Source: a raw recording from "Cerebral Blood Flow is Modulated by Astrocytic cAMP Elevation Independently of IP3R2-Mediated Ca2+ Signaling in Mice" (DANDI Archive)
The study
The authors ask whether a rise in astrocyte cAMP changes brain vessel diameter, and whether that needs calcium release through the IP3 receptor type 2. bPAC, a bacterial adenylyl cyclase that makes cAMP under blue light, was expressed in mouse cortical astrocytes by AAV. The collection also holds calcium and blood-plasma imaging, controls, IP3R2 knockouts, startle and whisker stimulation.

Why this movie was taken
It is one of several awake recordings with a 1 s blue-light pulse, from bPAC and control mice. This is a bPAC male, C57BL/6j, 11 weeks; somatosensory cortex from above, one-photon macroscope, mostly through thinned skull in this study (not stated for this file). Left: Pink Flamindo fluorescence in astrocytes, brighter as cAMP rises; vessels dark, single cells unresolved. Right: smoothed change from the first 18 s, mid-grey none, white brighter, black dimmer, ±21.4%. Clip 0 to 119.2 s, 150 frames about 0.8 s apart, each averaging 4 raw frames taken at 5 Hz; an excerpt of 1600. Blue light 18.9 to 19.9 s; the even flash then is light leak. Blood volume, movement and bleaching also change brightness; motion and bleaching uncorrected. No scale; possibly rotated or mirrored. It may be uneventful.

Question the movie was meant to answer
Does the astrocyte cAMP signal, or the appearance of the vessels, change after the blue-light pulse, and if so when, where and for how long?

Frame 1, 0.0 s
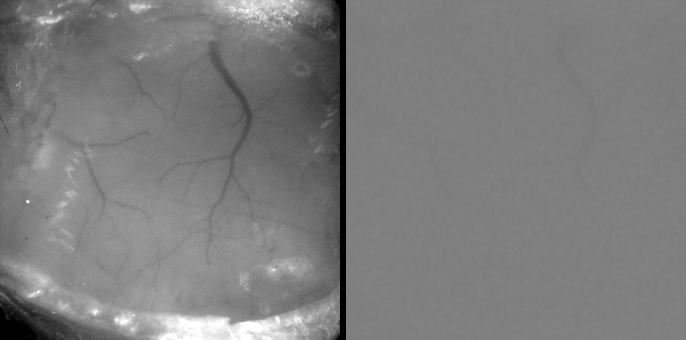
Astrocytes tile this patch of mouse somatosensory cortex and wrap their endfeet around its vessels, which places them to influence vessel tone. Normally, noradrenaline and other signals acting on Gs-coupled receptors raise astrocyte cAMP. Here bPAC bypasses those receptors, because blue light makes the enzyme convert ATP to cAMP inside the astrocytes, and phosphodiesterases then break it down. Pink Flamindo reports the balance of the two. The pulse at 18.9 s will test whether astrocyte cAMP alone is enough to change vessel calibre, which smooth muscle and pericytes ultimately set.

At present the system is at rest in an awake animal. Astrocyte fluorescence forms a continuous haze, with no cells resolved, and a large surface vessel and its tapering branches stand out dark because haemoglobin absorbs light and the lumen holds no sensor. Whether this trunk is an artery or a vein cannot be settled from its shape alone. The change map is almost uniformly mid-grey, so cAMP is close to its baseline average across the tissue. The vessels are faintly darker than their average, the main trunk most clearly and the separate tree to its left only just, probably from slightly more blood, as awake vessels fluctuate spontaneously. The bright rim is probably bone or cement, not active astrocytes.

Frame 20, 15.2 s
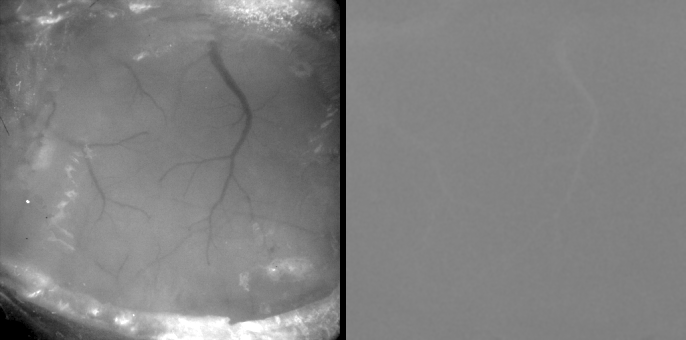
The vessels are fluctuating spontaneously while astrocyte cAMP stays near baseline; the blue light has not yet come on. The tissue haze wavers by only about 1% above and below its average, with no patch building up, so this is probably small drift in blood volume or illumination, not cAMP signalling.

The main trunk and the separate vessel tree to its left, faintly darker than average at the start, turn faintly brighter at 4.0 s, darker again by 7.2 s, and brighter once more at 15.2 s. Because haemoglobin absorbs the light, brightening confined to the vessels suggests that they hold slightly less blood, probably through a small constriction, although no narrowing can be measured. The tissue brightens by about 1% with the dip at 4.0 s and somewhat less with the one at 15.2 s, as it would if it too held less blood. The two dips lie about 11 s apart, close to the 0.05 to 0.25 Hz range of vasomotion in awake mouse cortex (PMC12361817). Arousal or movement could also make two trees change together. At rest the trunk's contrast stays within about 10% of its average, so any vessel response after the pulse must exceed that.

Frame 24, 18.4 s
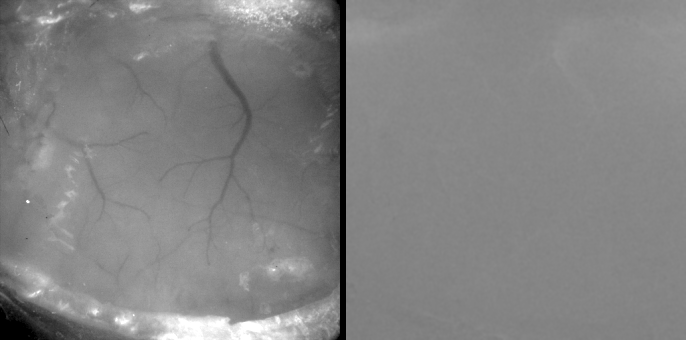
The vessels remain in spontaneous fluctuation, and astrocyte cAMP still shows no clear rise on the eve of the blue-light pulse. The main trunk's slight brightening fades into the tissue by 16.8 s, so its apparent loss of blood reversed within a couple of seconds, faster than a lasting change in tone would.

From 17.6 s a different pattern appears: the tissue brightens weakly near the upper margins of the window, and a thin bright line follows the upper trunk. Because this starts over a second before the light, bPAC cannot have caused it. A small movement of the awake mouse is the likeliest explanation, since the change hugs the window's margin and a narrow line can come from a displaced vessel edge; a brief dip in blood volume could do the same. Local cAMP signalling is less likely, though not excluded. This disturbance overlaps the start of the test, so early vessel changes after the pulse need cautious reading.

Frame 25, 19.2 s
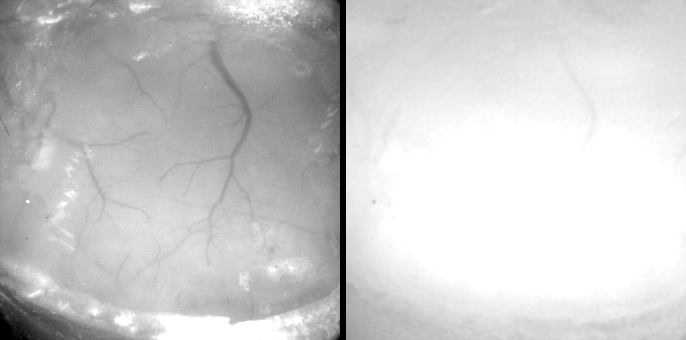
The blue light is now on, so bPAC in the astrocytes should be switching into its active state and starting to make cAMP, but this frame cannot show it. The whole window brightens within one frame, over bone and tissue alike, which fits light leak. Any early Pink Flamindo rise would be hidden beneath it, and the change map is saturated over the central and lower cortex.

The broad, smooth peak there probably reflects mainly where the blue beam falls, so bPAC may be driven hardest in that region. The main trunk brightens less than its surroundings, probably because haemoglobin absorbs blue light strongly; this need not mean dilation, and the raw view shows no obvious calibre change.

In other work, bPAC stays active for roughly ten to twenty seconds after illumination, so cAMP synthesis should outlast the pulse. The real test is whether brightness stays above baseline once the light goes off at 19.9 s.

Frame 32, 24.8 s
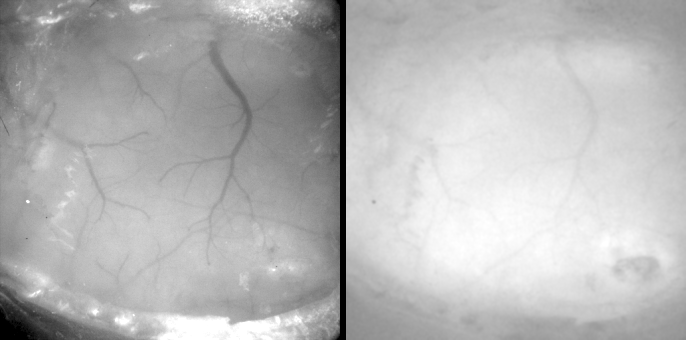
The astrocytes hold raised cAMP after the blue light ends. Pink Flamindo stands about 18% above its pre-pulse level at 20.8 s, the first frame clear of the leak, and stays on that plateau until 23.2 s, so nearly all of the rise is complete within about a second of the light going off. It is strongest in the lower centre, at about 22%, where the flash also peaked. In two control recordings the brightness is back within about 1% of baseline by 20.8 s, so neither leak nor sensor photoactivated by blue light readily explains what persists here. Photoactivation of another mApple-based sensor fades within about 1 s (PMC11095934), and blue light alone raised Pink Flamindo little in cultured cells (PMC5544736). The speed suits bPAC, since currents gated by the cAMP it makes in neurons peaked about 1 s after a brief flash (PMC8522238). The bony rim gains only about a third as much, probably as scattered sensor light, and a bright patch near the lower margin is likewise diluted by static bone or cement signal.

The vessels stand out more as the sensor around their sensor-free lumens brightens, but this does not account for everything. Trunk contrast is up by about 3 to 15% at 20.8 s, depending on the segment, then reaches about 20% at 24.0 s, when the tissue has already dimmed slightly. This exceeds the resting swings, so the vessels have probably gained blood about 4 s after the pulse. The trunk shows no measurable widening yet, and a slight brain shift that began at 17.6 s lasts until shortly before then.

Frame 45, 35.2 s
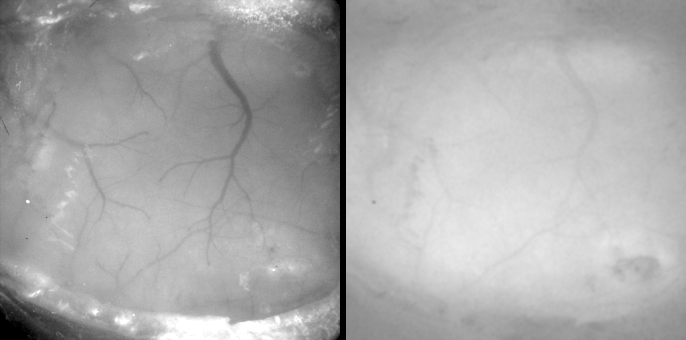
The astrocytes still hold raised cAMP about 15 s after the light, but the signal is now draining slowly. Pink Flamindo falls from about 17% to 14% above baseline across the cortex and remains strongest in its lower part. Probably bPAC is returning to its dark state, letting phosphodiesterases outpace synthesis; in neurons, currents gated by bPAC-made cAMP halved in about 10 s (PMC8522238).

The vessels fluctuate on top of this. The main trunk and left tree are darker than the tissue at 26.4 s, weaken by 30.4 s, almost vanish at 32.0 s and return by 33.6 s. At 32.0 s the tissue also brightens briefly, by about 1.5 to 2%, so a transient fall in blood volume probably unmasked fluorescence, rather than new cAMP. The oblique lower vessel behaves differently: its contrast climbs to about 50% above its pre-pulse level by 30.4 s, when the trunk has already weakened, and it dips only to about 25% at 32.0 s. That is far beyond its resting swings of roughly 15%, so it has probably gained blood later than the trunk did. It may be of another type, perhaps a vein filling after an artery, or simply lie in cortex with a larger sensor gain. The short reversals resemble resting vasomotion, but they ride on raised vessel contrast, which two control recordings do not show; calibre changes by no more than a few percent.

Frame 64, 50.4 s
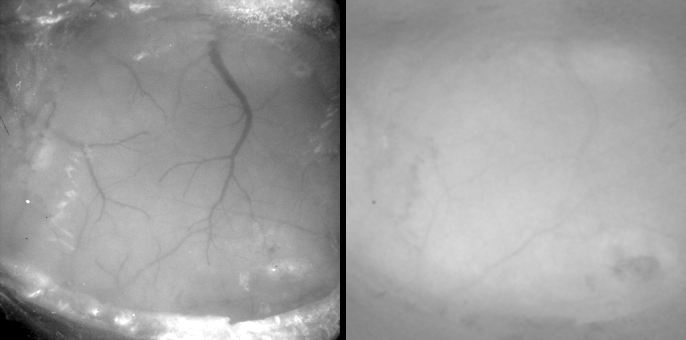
The astrocytes are clearing their cAMP rise slowly, and about 30 s after the light they have not returned to baseline. Pink Flamindo fades smoothly across the whole cortex to a little over half of its peak gain, and remains highest in the lower centre, at about 13%, with the upper cortex at about 9%. If bPAC closes with the kinetics reported elsewhere, synthesis should now be low, so phosphodiesterase breakdown probably sets this pace. Bleaching explains little of it, because two control recordings lose no more than about 1 to 2% under the same imaging; the bony rim dims because it had risen with the cortex, as scattered sensor light would.

The vessels stay altered while cAMP falls. The trunk is distinct at 37.6 s, blends almost completely into the tissue at 46.4 s and faintly returns by 50.4 s, so brief blood-volume swings continue. Part of its lost contrast is expected as the sensor around a sensor-free lumen dims. Its apparent width, however, is creeping up, about 4% above the pre-pulse width on average. Control trunks do not widen, so this is probably a slight dilation, although it is smaller than the image can resolve directly. The oblique vessel keeps about 30 to 40% more contrast than before the pulse.

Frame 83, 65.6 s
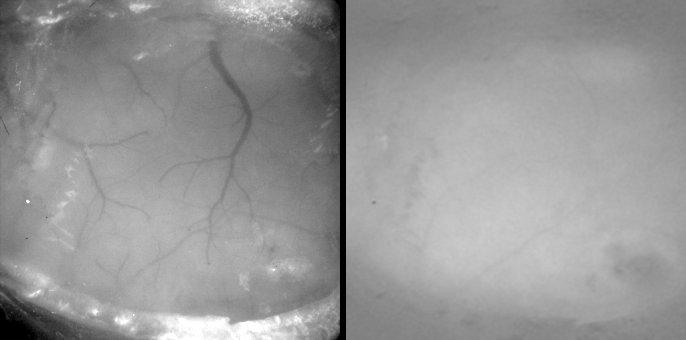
The astrocytes are still slowly losing their cAMP rise, and about 46 s after the light Pink Flamindo is down to roughly half of its peak gain. The decline is gradual and shared across the cortex, with no new rise or spreading front, and the lower centre stays highest, at about 11% against 7% in the upper cortex. A widespread decay with this fixed pattern fits many astrocytes each breaking down cAMP in place. Bleaching and photoactivated sensor fit less well, since two control recordings show neither a lasting rise nor a comparable decline.

One small area beside the bright patch near the lower margin loses its gain faster than the lower centre. A second recording from this mouse develops a dark area in the same place after the pulse, so an accidental shift is unlikely; a fixed property of that spot, such as its blood supply or what lies over it, is likelier, and faster local cAMP clearance cannot be excluded.

The trunk is now barely darker than the tissue in the change map, yet it measures about 5 to 6% wider than before the pulse, the largest widening so far. Since the sensor signal is falling, sensor gain cannot explain a growing width, so a slight dilation is probable, though it remains below what the eye can see in the raw view. The oblique lower vessel still has about a third more contrast than before the pulse.

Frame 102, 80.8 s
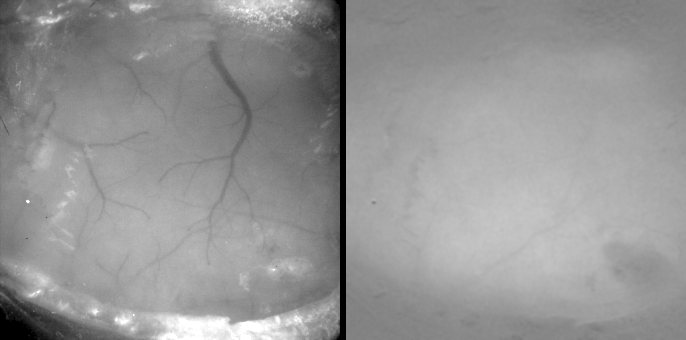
The cortex goes through two brief falls in blood volume, probably from spontaneous vasomotion or arousal, on top of the slowly fading sensor signal. At 69.6 to 70.4 s and again at 76.0 s the tissue brightens broadly by about 2.5%, and the upper trunk becomes brighter than its surroundings, while the oblique lower vessel almost disappears. Both reverse within about 2 to 3 s. A sensor-free lumen should not brighten more than the tissue if astrocyte cAMP rose, but it would if less haemoglobin absorbed the light, as in a small constriction. The first episode comes with a slight displacement of the vessels, so the mouse probably moved, whereas the second comes with almost none, so movement alone cannot explain both. The slight widening of the trunk seen earlier largely lapses around the first episode. The oblique vessel shifts in step with the trunk here, so these two swings give no sign that it is of a different type.

Between these episodes, Pink Flamindo remains above baseline about 61 s after the light, at about 11% in the lower centre. The area beside the lower bright patch has darkened further and persistently, and keeps only about half of the gain of its neighbour. Because another recording of this mouse shows the same thing there, a lasting local difference in blood, optics or clearance is likelier than a brief movement.

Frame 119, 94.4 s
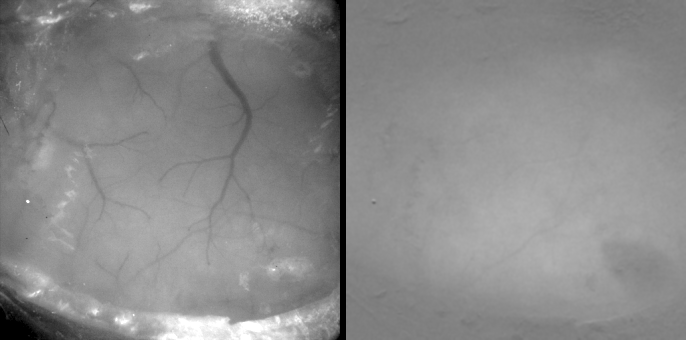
The astrocytes' remaining signal falls noticeably here, but part of that drop is probably blood returning to the cortex rather than cAMP being cleared. Around 84.8 s the tissue brightens by almost 2%, the upper trunk turns faintly brighter than its surroundings and the oblique lower vessel almost vanishes. By 88.0 to 89.6 s the tissue has dimmed and that vessel, with faint traces of the left tree and trunk branches, is darker than its surroundings again. Less haemoglobin followed by more would explain both changes, as in the two earlier episodes, and this one is weaker. It comes with little displacement of the vessels, which favours a vascular cause over movement. The trunk's width is back within about 1% of its pre-pulse value.

Beneath this, the slow decay continues without a new rise. About 75 s after the light, the upper cortex is still some 3 to 4% above its pre-pulse level and the lower centre about 7%. Since the lower centre gained most, it would be expected to return last as cAMP is broken down; bleaching adds little, judging from control recordings. The dark area beside the lower bright patch persists, so a lasting local blood or optical change remains likelier than cAMP signalling there.

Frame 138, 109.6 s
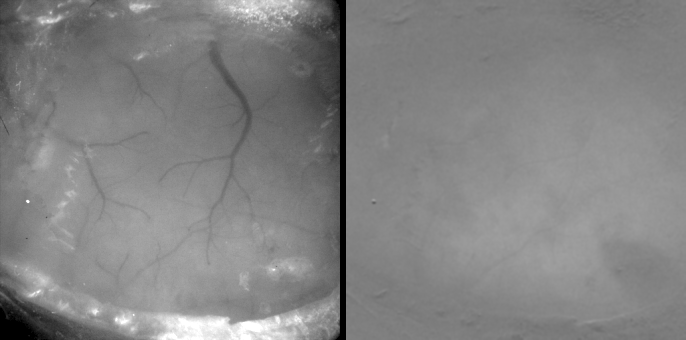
The astrocytes' sensor signal is now close to its pre-pulse level, while the vessels keep fluctuating much as they did before the light. About 90 s after the pulse, the upper and left cortex is within about 1% of baseline and the lower centre about 4% above it. This fits the tail of cAMP breakdown. Because a slow downward drift of 1 to 2% is possible, a near-zero change does not prove that cAMP has fully returned to rest.

The upper trunk turns faintly brighter than the tissue at 99.2 s and blends in by 102.4 s. A clearer fall in blood volume follows: the trunk brightens from 104.8 s, the tissue brightens by about 2.5% to a peak at 106.4 s, the oblique vessel disappears, and by 107.2 s the trunk has faded again. This is as large as the earlier episodes at 70.4 and 76.0 s, and again tissue and vessels brighten together, as they would if both held less haemoglobin. Displacement of the vessels is slight, so vasomotion or arousal-linked constriction is likelier than movement. By 109.6 s the oblique vessel is distinct again, with about a third more contrast than before the pulse although little sensor gain remains, so it probably still holds some extra blood between dips. The trunk shows no such excess, and its width is close to the pre-pulse value.

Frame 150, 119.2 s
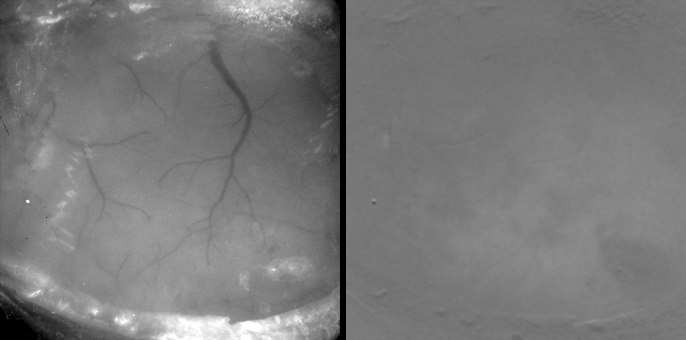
The astrocytes' sensor signal has now essentially returned to its pre-pulse level, about 99 s after the light. Only the lower centre stays barely above baseline, by about 1%, while the upper and left cortex lies about 1.5% below it. This undershoot probably reflects slight bleaching or a little extra blood rather than cAMP falling below rest, because the rim has dipped by as much. The fading lower centre has become patchy, perhaps from local blood content.

The vessels keep fluctuating: the oblique vessel fades at 112.0 s, returns at 113.6 s, nearly vanishes at 115.2 to 116.0 s, and is back by 117.6 s. The upper trunk brightens faintly with both losses. These are small, reversible blood-volume swings or slight movement.

Overall, the pulse was followed by a widespread rise that fell to half in about 40 s and was gone in about 100 s. The matching control recordings lack it, so bPAC-driven cAMP is much the likeliest cause. The vessels also responded, modestly: their contrast rose within about 4 s, the oblique vessel kept its excess longest, and the trunk measured about 5% wider around 50 to 65 s before narrowing again. Sensor gain around a sensor-free lumen inflates contrast, so a blood gain with slight dilation is probable rather than proven.

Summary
Cortical astrocytes wrap vessels with endfeet, and here carry bPAC, which makes cAMP under blue light; phosphodiesterases break cAMP down. Pink Flamindo reports the balance, while haemoglobin in vessels absorbs light. Before the pulse, the tissue signal stayed within about 1% of baseline, with small vessel swings at 4.0 and 15.2 s and a slight movement from 17.6 s. Light leak hid the astrocytes' response at 19.2 s. By 20.8 s the cortex stood about 18% above baseline, most in its lower centre (about 22%), where the flash was also strongest. It held that level until 23.2 s, then declined mostly smoothly to half by about 62 s, a quarter by about 95 s and baseline by 119.2 s. Two control recordings show only the leak, so the lasting rise is best explained by bPAC-made cAMP and its breakdown. Vessel contrast also rose, peaking in the trunk at 24.0 s and in the oblique vessel near 30 s, and the trunk measured about 5% wider around 50 to 65 s. Brief tissue brightenings at 32.0, 70.4, 76.0, 84.8 and 106.4 s probably reflect less blood.

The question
The movie answers most of it. Pink Flamindo rises across the cortex with the pulse, strongest in the lower centre, is essentially complete by 20.8 s, and falls back over roughly 100 s. The exact onset is hidden by leak at 19.2 s. Controls return to baseline by 20.8 s and drift by only about 1 to 2% afterwards, so photoactivated sensor and bleaching contribute little. The vessels probably respond as well. Trunk contrast rises by about 20% at 24.0 s, against resting swings within 10%, and the oblique vessel by about 50% at 30.4 s, with some excess left between dips at 109.6 s. The trunk's width grows by about 4 to 6% between 36 and 66 s and then returns. In controls neither contrast nor width rises. Part of the contrast is only sensor brightening around a sensor-free lumen, and the widening is below the resolution of the image, so extra blood with slight dilation is probable, not proven.

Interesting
1. The oblique vessel and a thin branch beside the left tree gain more contrast, relative to rest, than the wider trunk, and keep it longer: at 50.4 s they are up by about 44% and 27%, the trunk by about 6 to 9%. The oblique vessel is still up by a third at 109.6 s, when the sensor gain is nearly gone, so it probably gained blood, perhaps as a vein filling after the arteries. A second recording from this mouse shows a similar rise there. Confidence is moderate. Plasma-dye diameter measurements, with arteries and veins identified, would test this.

2. A dark oval beside the lower bright patch emerges from about 50 s, is clear by 80.8 s and persists at 119.2 s; the spot visible from the start is the bony patch itself, whose signal gains little. The same oval appears in another recording of this mouse, so it is a reproducible local feature. Local blood, overlying fluid or bone, or faster clearance could cause it. I am confident that it recurs, but not of its cause. Reflectance imaging at a haemoglobin isosbestic wavelength and repeated no-light trials would help.

3. Tissue and trunk brighten while the oblique vessel fades, at 70.4, 76.0, 84.8 and 106.4 s. Only the first comes with a clear displacement of the vessels, which suggests shared vasomotion or arousal-linked constriction more than movement. Confidence is moderate. Pupil and locomotion recordings with motion correction would separate these.

